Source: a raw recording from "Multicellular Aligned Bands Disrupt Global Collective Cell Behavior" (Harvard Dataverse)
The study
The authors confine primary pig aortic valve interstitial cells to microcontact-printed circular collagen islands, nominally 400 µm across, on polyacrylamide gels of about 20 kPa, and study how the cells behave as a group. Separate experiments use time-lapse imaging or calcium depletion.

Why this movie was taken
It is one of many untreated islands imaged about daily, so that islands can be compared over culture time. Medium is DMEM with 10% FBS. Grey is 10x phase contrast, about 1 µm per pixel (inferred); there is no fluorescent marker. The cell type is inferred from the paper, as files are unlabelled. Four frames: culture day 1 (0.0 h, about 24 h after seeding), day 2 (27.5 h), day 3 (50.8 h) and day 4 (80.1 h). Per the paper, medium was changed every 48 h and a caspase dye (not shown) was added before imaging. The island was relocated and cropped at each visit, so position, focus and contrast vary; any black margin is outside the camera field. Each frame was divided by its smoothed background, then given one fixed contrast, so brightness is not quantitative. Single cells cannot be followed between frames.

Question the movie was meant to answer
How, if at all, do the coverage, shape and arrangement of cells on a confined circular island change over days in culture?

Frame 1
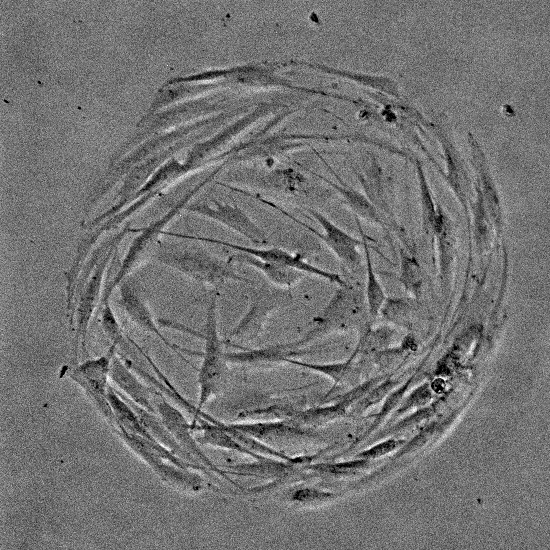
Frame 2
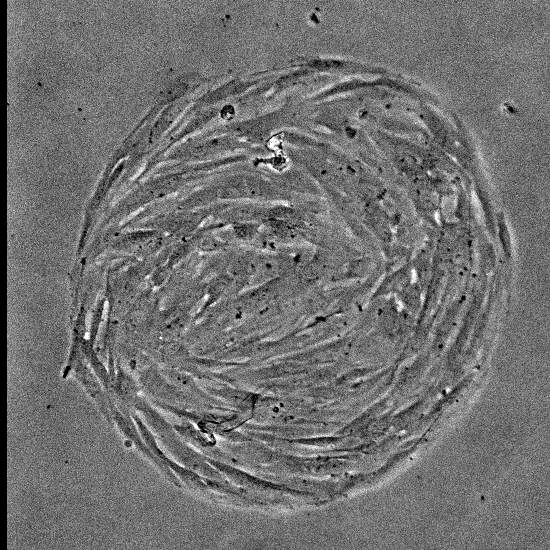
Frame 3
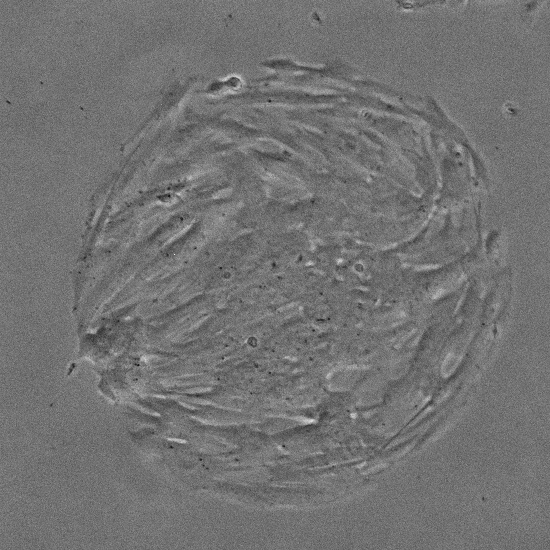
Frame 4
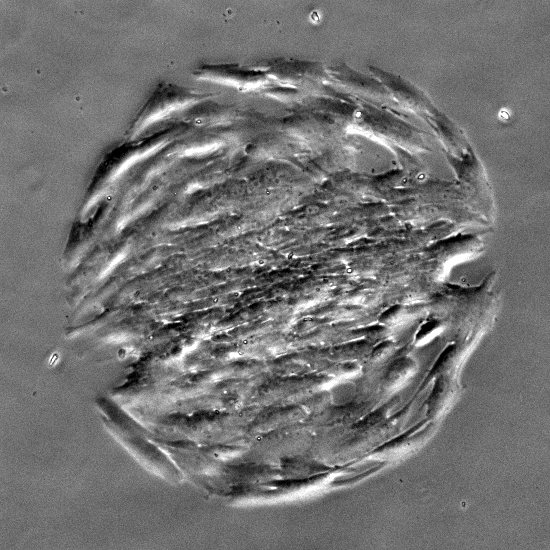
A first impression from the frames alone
One alignment defect starts well inside its expected resting radius and ends at or beyond the rim, as if the edge stopped holding cells tangential. At 27 h the notes place one turn about 150 µm from the centre and the other about 80 µm, on an island of roughly 200 µm radius. By 53 h the inner one is a hook of curved cells close to the rim, and by 80 h no turn remains and cells meet the edge nearly end-on at both poles. Theory for passive elongated particles held parallel to a circular wall, and work on other confined spindle-cell sheets, place the two defects near two thirds of the radius, here about 130 µm. One defect therefore seems to have crossed that position and kept going. Either the rim no longer imposes tangential alignment at the poles, or contraction and rim detachment drove the defect out. Defect expulsion as a step before edge failure is the most novel reading, but four frames cannot give the path, and the turn seen at 53 h may not be the one seen at 27 h.

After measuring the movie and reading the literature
Alignment defects shift outward; some leave through the rim
On four round islands of heart-valve cells, eight of nine sharp-turn points in the alignment pattern lay farther out or were not found a day later, but only three, on two islands, had clearly left through the rim by the last image.

What is missing comes first. The order of events, and whether contraction drives them, cannot be tested with daily frames, and no force or movement was measured.

Heart-valve cells on a disc line up along the rim, which forces the pattern inside to contain points of sharp turning, the +1/2 defects. In this island the two defects are real: at 27 h they sit at 0.35R and 0.64R in all 75 settings. At 51 h the inner one is at about 0.68R and the outer one is gone. At 80 h neither is found in 66 of 75 settings. The reader's end points hold but one step was misread: at 51 h the inner defect had only arrived at the classical 0.669R, and it was the other that left first.

At both poles the rim cells turn end-on: alignment falls from 0.83 to -0.88 and from 0.85 to -0.31. Pooled over four islands, rim alignment is low near the day-2 poles on day 3 (p = 0.027) and in the last frame (p = 0.002), but not on day 2 (0.18). No island is significant alone, and 9-2 shows no pole-specific drop on day 3. A missing defect and an end-on rim are largely the same fact, since the pattern cannot lose its charge unless the rim winding changes.

From day 2 to day 3, 8 of 9 defects are farther out or not found; one in 9-2 moves inward. The movement is not steady: on 24-2 one moves inward from day 1 to 2, on 9-2 one returns from 0.85R to 0.71R by day 4, and on 15-1 defects remain at day 4. Clear exit is seen for 3 of 9, on 2 of 4 islands. In 2 of these 3 it is seen with little edge retreat; in the third, exit and notch appear together. By eye, 7 of 8 poles show some edge loss in the last frame, but the automatic measure supports this only weakly and post hoc (combined p = 0.016) and finds nothing on main.

Could processing have made this? The day-3 frames are low in contrast, but day-2 frames degraded to the same signal ratio keep their defects within about 0.07R. Cropping shifts of 6 px do not matter on main. Daily excerpting does leave identity and order open.

Best account: the end of the stream loses its tangential rim cells and the defect can leave there. The strongest rival is that the strand peels first. The source paper could not be opened. Nearest opened work is PMC8767198; what remains new is exit through a rim that no longer holds cells parallel, a new case of a known kind.

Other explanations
1. Rim strand detaches first, and the defect vanishes with its cells (0.25). For: at 15-1 SW and 24-2 top, notch and disturbed pattern appear at the same visit. Against: main SW and 24-2 bottom lose the defect with little edge retreat. Loss of a one-cell rim strand first cannot be excluded at daily sampling.

2. Relaxation to the 0.67R position as the sheet becomes confluent (0.15). It is enough for main NE from 27 to 51 h (0.34 to 0.69), and for 9-2 0.54 to 0.69. Against as a full account: 0.83-0.86R in 9-2 and 15-1, and three losses.

3. Image quality or analysis artefact (0.05). Day-2 frames degraded with noise and blur to the day-3 signal ratio keep their defects at the same radii: main 0.33-0.34 and 0.63; other islands within about 0.07R. So the day-3 shift is not made by low contrast.

4. Other cells or an upper layer produce the day-3 turn (0.05). Not testable with daily frames.

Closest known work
Nearest opened: PMC8767198, which reviews Duclos et al. (not opened): spindle cells in a disc carry two +1/2 defects with energy minimum at 5^(-1/4) = 0.669R when the wall holds cells tangential. Same: two +1/2 defects, several near 0.67R. Left as new: shift beyond that radius, and loss of defects where the rim stops being tangential.

PMC13469578 (opened in part): model, citing MDCK experiments, in which alignment defects focus strain and can start holes. Same: tissue failure near +1/2 defects. Differs: epithelium, interior holes, no confined rim.

PMC10019763 (opened in part): contractile myoblast sheets with self-propelled +1/2 defects and crisscross layering. Differs: no confining edge.

PMC11285874 (opened in part): cells detach at the pattern edge on compliant gels. Differs: 3D aggregates, no defect analysis.

PMC10334361: source, not openable.

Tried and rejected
Texture masks for island area took in debris; circles were refitted, with two set by hand. Winding at 0.94R was too noisy to use. The automatic notch measure missed a visible notch, so its null on main does not count, and its combined p is post hoc. Rejected: that the inner defect had passed the resting radius by 51 h; that all poles move steadily outward; that defects are gone for good in 15-1. The 8-of-9 count is not independent across defects on one island, so no sign-test p is claimed.

